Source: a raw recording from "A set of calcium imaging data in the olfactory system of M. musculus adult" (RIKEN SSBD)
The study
In vivo two-photon GCaMP imaging of the adult mouse olfactory system (sensory neuron cell bodies, their axon terminals in glomeruli, and mitral/tufted cells), comparing activity during nasal airflow (natural breathing, artificial sniffing or continuous flow) and during odors at several dilutions.

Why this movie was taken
It is one of a series of short scans of the dorsal bulb in an anesthetized mouse, showing GCaMP3 in mitral/tufted cell dendrites in glomeruli. No odor is listed; airflow condition and sniff times are unknown. Both panels show the same 509 x 64 µm strip, 0.66 µm per pixel (enlarged 3x). Top: gray fluorescence, fixed contrast, lightly smoothed. Bottom: dF/F, 5 µm Gaussian blur; black no change, red +12%, yellow +32%, white +60% or more, blue -10%, cyan -20%. The reference is the mean of the whole movie, not a resting baseline, so blue means below that mean, not necessarily inhibition. Detector offset was not subtracted, and motion and bleaching were not corrected. 120 frames, 0.069 s apart, 0.0 to 8.2 s from recording start. The recording was not chosen for its content and may be uneventful.

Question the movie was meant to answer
Without a listed odor, does fluorescence in mitral/tufted dendrites change over time, and if so where, with what timing, and alike or differently across the strip?

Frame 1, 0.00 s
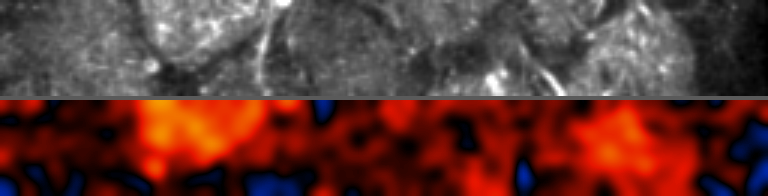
Mitral and tufted cells, the bulb's output neurons, each send an apical dendrite that ends as a tuft inside a glomerulus. There it receives glutamate from sensory axons that all express the same odorant receptor, and local juxtaglomerular interneurons shape that input. GCaMP3 brightens when calcium enters these dendrites during synaptic drive and spiking. Several tufts lie side by side here as textured, rounded territories, separated by darker gaps that probably hold vessels and unlabelled interneurons. Bright thin processes along the borders are probably dendrites. In other work, nasal airflow without odor drives sensory neurons, at least partly by mechanosensation (PMC7378796), so breathing alone can drive some glomeruli; this scan asks whether that kind of unprompted activity appears here.

The strip is already unevenly active. The bright upper left tuft, cut by the strip's edge, sits roughly 18% above its movie mean, and the rounded right tuft roughly 11%, reaching 16% in its core, while most neighbours are only slightly above theirs. A small bright profile beside the upper left tuft is raised too, perhaps a dendrite or soma belonging to it. Because the rise follows glomerular outlines, bleaching or a global brightness shift alone is unlikely to explain it. Two other strips from this series also begin 8–10% high on average, though, so scan onset may contribute. A preceding sniff may have driven these two tufts, but one frame cannot show whether calcium is rising or falling.

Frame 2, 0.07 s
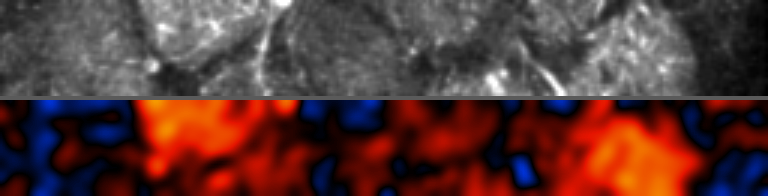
The same two glomeruli stay active, so their raised calcium is a sustained state of those tufts and not single-frame noise. The upper left tuft remains roughly 16% above its mean, slightly lower than before. The rounded right tuft has risen from about 11% to 15%, with the increase filling more of its outline. This could mean the upper left tuft is past its peak while the right is still loading calcium, as if their sensory inputs had different latencies within one sniff. A few percent over 69 ms is within the flicker seen elsewhere, though, so that remains a guess.

The territory at the far left and several interglomerular gaps have slipped to or just below their means in patches that ignore glomerular borders. That looks more like photon noise than inhibition. With the neighbours lower, the two active glomeruli stand out more clearly, which fits drive through particular receptor channels better than a strip-wide brightness change.

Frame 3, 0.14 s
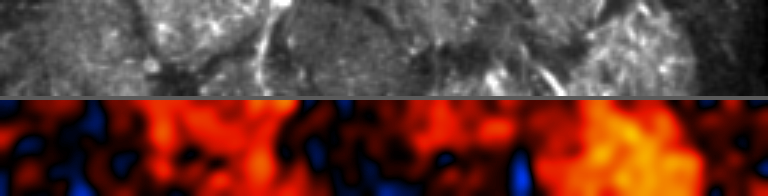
The two active glomeruli are now diverging. Calcium is still building in the right glomerulus, whose tuft has climbed to roughly 21% above its mean and is raised across nearly its whole outline. The upper left tuft has slipped to roughly 11% and become patchier. Both trends have held over three frames, which strengthens the earlier guess that the upper left tuft is past its peak while the right is still rising. Opposite changes at the same moment also argue against a shared brightness drift.

Different receptor channels probably receive their sensory drive at different delays within one breath, or their juxtaglomerular inhibition curtails it at different times. GCaMP3 reports calcium with a lag and decays slowly, so the underlying spiking in the upper left tuft probably slackened before this fall became visible.

The bright process along the upper left tuft's border has doubled its rise to about 13% while that tuft falls, so it may carry the activity of a different glomerulus. The upper middle tuft has warmed to about 10%, but one patchy frame does not yet make it a third responder.

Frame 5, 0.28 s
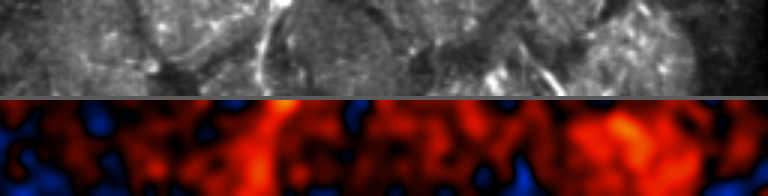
Calcium is now falling in both active glomeruli, so the drive to the right tuft has probably weakened too, about a tenth of a second or more after the upper left. The right tuft kept a core near 25% at 0.21 s while its margins faded, then dropped to roughly 11%. The upper left tuft has sunk almost to its mean. This supports a staggered rise and fall, as expected if the two receptor channels follow one breath at different latencies, though the breath itself is not recorded. In solution at body temperature, GCaMP3 loses calcium with a half-time near 0.13 s (PMC4630588), so the right tuft's halving over 0.14 s can be clearance alone if its drive stopped abruptly.

The upper middle tuft filled in to about 12% at 0.21 s, with the right tuft still high, and then faded, making it a candidate third responder. The bright process along the upper left tuft's border stays near 12%. Because it brightened while that tuft was falling, it is more likely a dendrite serving another glomerulus than one clearing the tuft's calcium late. A displacement of so thin a structure could also change its signal.

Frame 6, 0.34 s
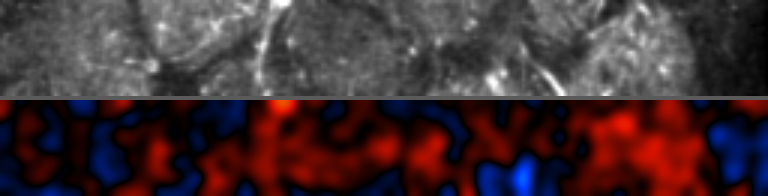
The right glomerulus is still losing calcium, which suggests that the drive to its mitral/tufted dendrites has weakened and clearance now dominates. Its tuft has dropped from roughly 11% to 6–7% above the mean, with a core near 10%, and the fall spans most of the tuft, as expected if these dendrites share one receptor channel's input. It remains the most extensive raised territory. The upper left tuft is at its mean, so the right tuft is still trailing it. Because the reference is the movie mean, neither tuft has necessarily reached rest.

The bright process beside the upper left tuft has now dimmed along most of its length to about 5%, with only its upper end still clearly raised. It has risen and fallen with the right tuft more than with its neighbour, which favours a dendrite following another glomerulus's drive, though displacement is not excluded. A thin strip between bright profiles left of the right tuft sits low, as it has since the start, so it is not evidence of new inhibition.

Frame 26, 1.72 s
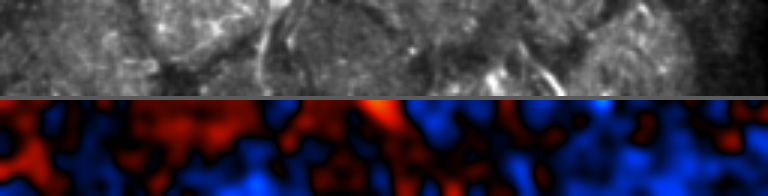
The tufts now appear to be pulsing in sequence, as expected if each receptor channel is driven at its own phase of a repeated airflow cycle. The right tuft did not simply decay: it rebounded to about 11% at 0.48 s, 9% at 0.83 s and 3–4% at 1.17 and 1.59 s, dipping below its mean from 1.04 s onward between peaks. The interval is roughly 0.35 s. The upper middle tuft rises with it. The upper left tuft instead filled its outline to about 9% at 0.69 s and 8% at 1.10 s, when the right tuft was low. It is again 4–5% high now while the right tuft is about 4% low.

Such opposite timing cannot come from one shared brightness change. Breathing in anesthetized rodents runs at 2–4 Hz (PMC7378796), so airflow-locked drive is plausible. Movement in depth remains possible, though lateral shifts are small. The pulses are shrinking, and the below-mean troughs look like clearance between them, so inhibition need not be invoked.

A focal rise near 20% on the upper border of the dim central tuft appeared at 0.90 s and has returned. It may be one dendrite or juxtaglomerular cell, or tissue shifting against the gap.

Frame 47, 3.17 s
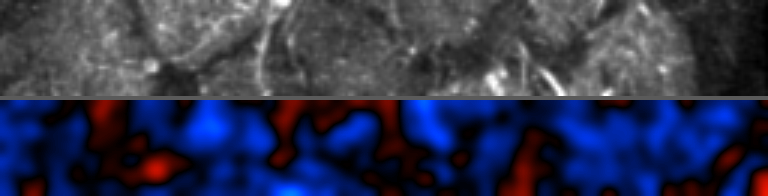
The mitral/tufted tufts keep pulsing weakly around a low calcium level. The right tuft swings between about 2% above its mean (1.86, 2.90 s) and about 8% below (2.42, 3.11 s), still near a 0.35 s beat, and is now about 4% low. Its repeated returns do not indicate deepening inhibition. The upper left tuft reached 4% at 2.07 s and 2% at 2.48 s, when the right tuft was low. Since 2.8 s it has stayed below its mean, now about 5%, so its drive has probably weakened for several cycles, though a change of focus could do the same.

The small bright profile beside the dark gap below that tuft did something separate. It brightened smoothly from about 2.5 s to a peak above 20% at 2.90 s and has declined to about 10%. A gradual rise and slower fall, without its neighbours, fits a calcium transient in one dendrite or juxtaglomerular soma better than a lateral shift; movement in depth is not excluded.

The thin process left of the right tuft, about 7% low until 2.0 s, has risen a few percent above its mean. Slow calcium entry or focus drift could explain that. The focal rise on the dim central tuft's border returned near 2.97–3.04 s and has faded.

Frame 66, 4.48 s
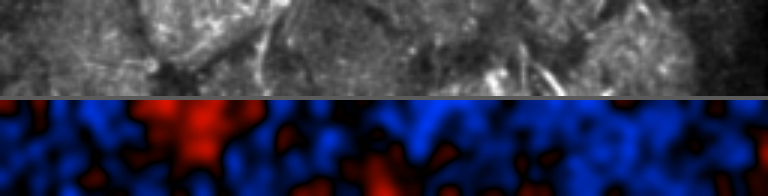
The upper left and right tufts again gain calcium at opposite moments, which fits separate receptor channels driven at different phases of one cycle. The upper left tuft filled its outline to about 6% at 3.52 s, sank to 8% below its mean by 3.86 s, and is now about 6% high while the right tuft is about 5% low. The right tuft peaked at 3.24, 4.00 and 4.28 s, reaching about 5% at the last. The territory below the upper left tuft and the bright border process rose with it on that beat, while the upper left tuft stayed slightly low.

The band that crosses tufts and gaps at the right tuft's peaks may be several glomeruli sharing a phase, with out-of-focus dendrites filling the gaps. Tissue movement in depth could add to it. A single movement would have to raise one tuft and lower its neighbour across a sharp glomerular border, so synaptic drive is the simpler reading, although the breath is not recorded. The upper left tuft does not pulse on every cycle.

The small profile by the dark gap has returned near its mean, so its earlier rise was transient. The dim central tuft shows no sustained response.

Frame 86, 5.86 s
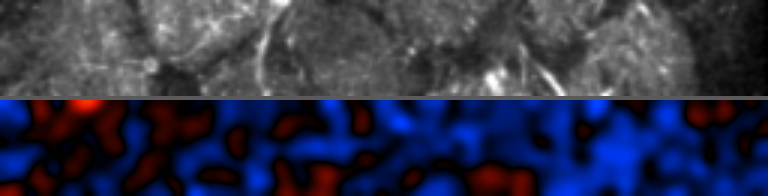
Calcium pulses continue to pass through the strip in glomerulus-specific order, so the upper left tuft's rise at 4.48 s belongs to a recurring pattern. That tuft fell to its mean at 4.62 s and rose again to 5–6% at 4.76 s, with the right tuft 6–7% low. The clearest sequence came next. The right tuft and the upper tuft beside it rose at 4.97–5.04 s, the latter to about 8%, along with the territory below the upper left tuft. The far-left territory followed at 5.11 s, averaging about 6%, and rose again to 4–5% around 5.5 s. Different receptor channels reaching their peaks at different delays within one breath would produce this order.

The right tuft remains mostly about 5% below its mean. It approached its mean at 5.66–5.72 s and dropped again, which matches its usual beat. These falls are near the limit of GCaMP3's clearance speed, so respiratory movement in depth may exaggerate them. A low level between weak pulses does not require inhibition.

The focal rise on the dim central tuft's border returned at 5.04–5.11 s, while the tuft itself stayed near its mean, so it is a local structure rather than a glomerular response.

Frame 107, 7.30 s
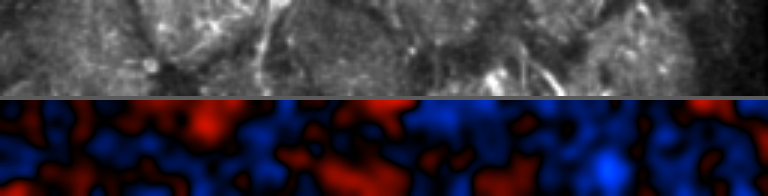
The right tuft gained calcium briefly and now rests a few percent below its mean, probably because weak drive still reaches it once per cycle. From 8% low at 5.93 s it rose to about 6% above its mean at 6.42 and 6.69 s, the largest pulses there since the first second, fell to 6% low by 6.97 s, and managed only about 3% at 7.10 s. Dark tissue beyond its outer edge rose by a few percent on the same beats, so out-of-focus fluorescence or movement contributes to these swings.

The upper left tuft moved the other way. It was 6% low at 6.49 s and 8–9% low at 6.76 s, and is now about 4% high as the right tuft sinks. This opposition across the strip still favours channels driven at different phases, although the breath is not recorded.

The dim central tuft is the least engaged of the large tufts. It averaged nearly 5% high at 6.55 s, along with the far-left territory, and its lower part has been only 3–4% high since 7.17 s. These rises do not repeat on the 0.35 s beat, so they are weak evidence for drive to that glomerulus.

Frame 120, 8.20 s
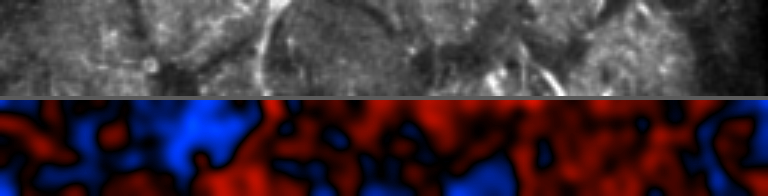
The upper left tuft made its strongest pulse since about 1 s, and the right tuft followed, so the alternation between these receptor channels persists to the end. The upper left tuft rose to about 8–9% at 7.66 s, filling its outline, while the right tuft was 2% low. The right tuft then reached 6% at 7.79 s as the upper left fell toward its mean. Before that the right had led, at 4% around 7.44 s while the upper left was 4% low. The right tuft returned to its mean at 7.92 s and is now about 3% high, while the upper left tuft has dropped to about 7% below its mean, with patches at −10%.

The present rise on the right also spreads across neighbouring tufts and gaps. That is what shared-phase glomeruli and out-of-focus dendrites would give, though movement in depth could contribute. The upper left tuft's low level during the others' peak is its usual phase, so it shows neither new inhibition nor, by itself, displacement.

The opening elevation was not repeated at its original size. Smaller pulses did recur across the scan with tuft-specific timing, which makes airflow-locked drive plausible but, without a breathing record, unproven.

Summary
Mitral and tufted cells receive sensory input in glomeruli, where axons expressing one odorant receptor converge on their dendritic tufts. GCaMP3 reports the resulting calcium. At 0.00 s the upper left tuft stood about 18% and the right tuft 11% above their means. The upper left tuft fell to its mean by 0.28 s, while the right tuft climbed to about 21% at 0.14 s before falling. Both then rebounded in shrinking pulses over the first second or so. Weaker pulses continued to the end at about 2.9 Hz (0.35 s). The right tuft, the upper tufts near it and the bright border process pulse nearly together. The upper left tuft is close to opposite in phase and less regular, the far-left territory lags the right tuft by about 0.12 s, and the dim central tuft shows no clear rhythm. A small profile beside the upper left tuft had a separate slow transient peaking at 2.90 s.

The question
Yes. Fluorescence changes without a listed odor, and differently across the strip. The largest change is the opening elevation, at 0.00 s in the upper left tuft and 0.14 s in the right. After it, the right tuft swings about 3% either side of its local level and the upper left about 2%, with single pulses up to 8–9% (upper left, 7.66 s). Timing changes sharply at the upper left tuft's outline, so one strip-wide brightness change cannot explain it. Lateral shifts stay under about half a micrometre, and the rhythmic signal follows tuft brightness more than edges, which argues against lateral movement. Movement in depth is not excluded, and dark tissue beside the right tuft pulses weakly too. Breathing under anesthesia has this rate, so airflow-locked drive at glomerulus-specific phases is the favoured reading, but without a breathing record it is unproven. Low values do not demonstrate inhibition.

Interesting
1. *Neighbouring glomeruli pulse at different phases of a 2.9 Hz rhythm.* In anesthetized mice, many tufted cells lock to the breath (PMC7378796), and receptor channels may differ in latency. Two other strips from this series show a similar 2.8 Hz rhythm whose phase also varies between territories. I am confident in the rhythm on the right, moderately so in the upper left tuft's opposite phase, and less so in the cause, because respiratory movement in depth or an aliased heartbeat could contribute. Record respiration and pulse, block the nostril, and image a calcium-insensitive fluorophore.

2. *A larger opening elevation that fades over about 1 s.* Both other strips also begin 8–10% high on average for a few frames, so something tied to scan onset, such as focus settling, early bleaching or a common trigger, probably contributes. Here the rise follows two tufts and peaks in them at different times, which favours activity on top of it, with moderate confidence. Image continuously before the analysed period and repeat the scan onset.

3. *A bright process beside the upper left tuft follows the right tuft's timing, not its neighbour's.* It rises as the upper left tuft falls (0.00–0.21 s), and its later pulses come within about 0.03 s of the right tuft's. It may be a dendrite serving a different glomerulus. Confidence is moderate for the timing and low for the anatomy. Trace it in a z-stack and image it faster with motion correction.

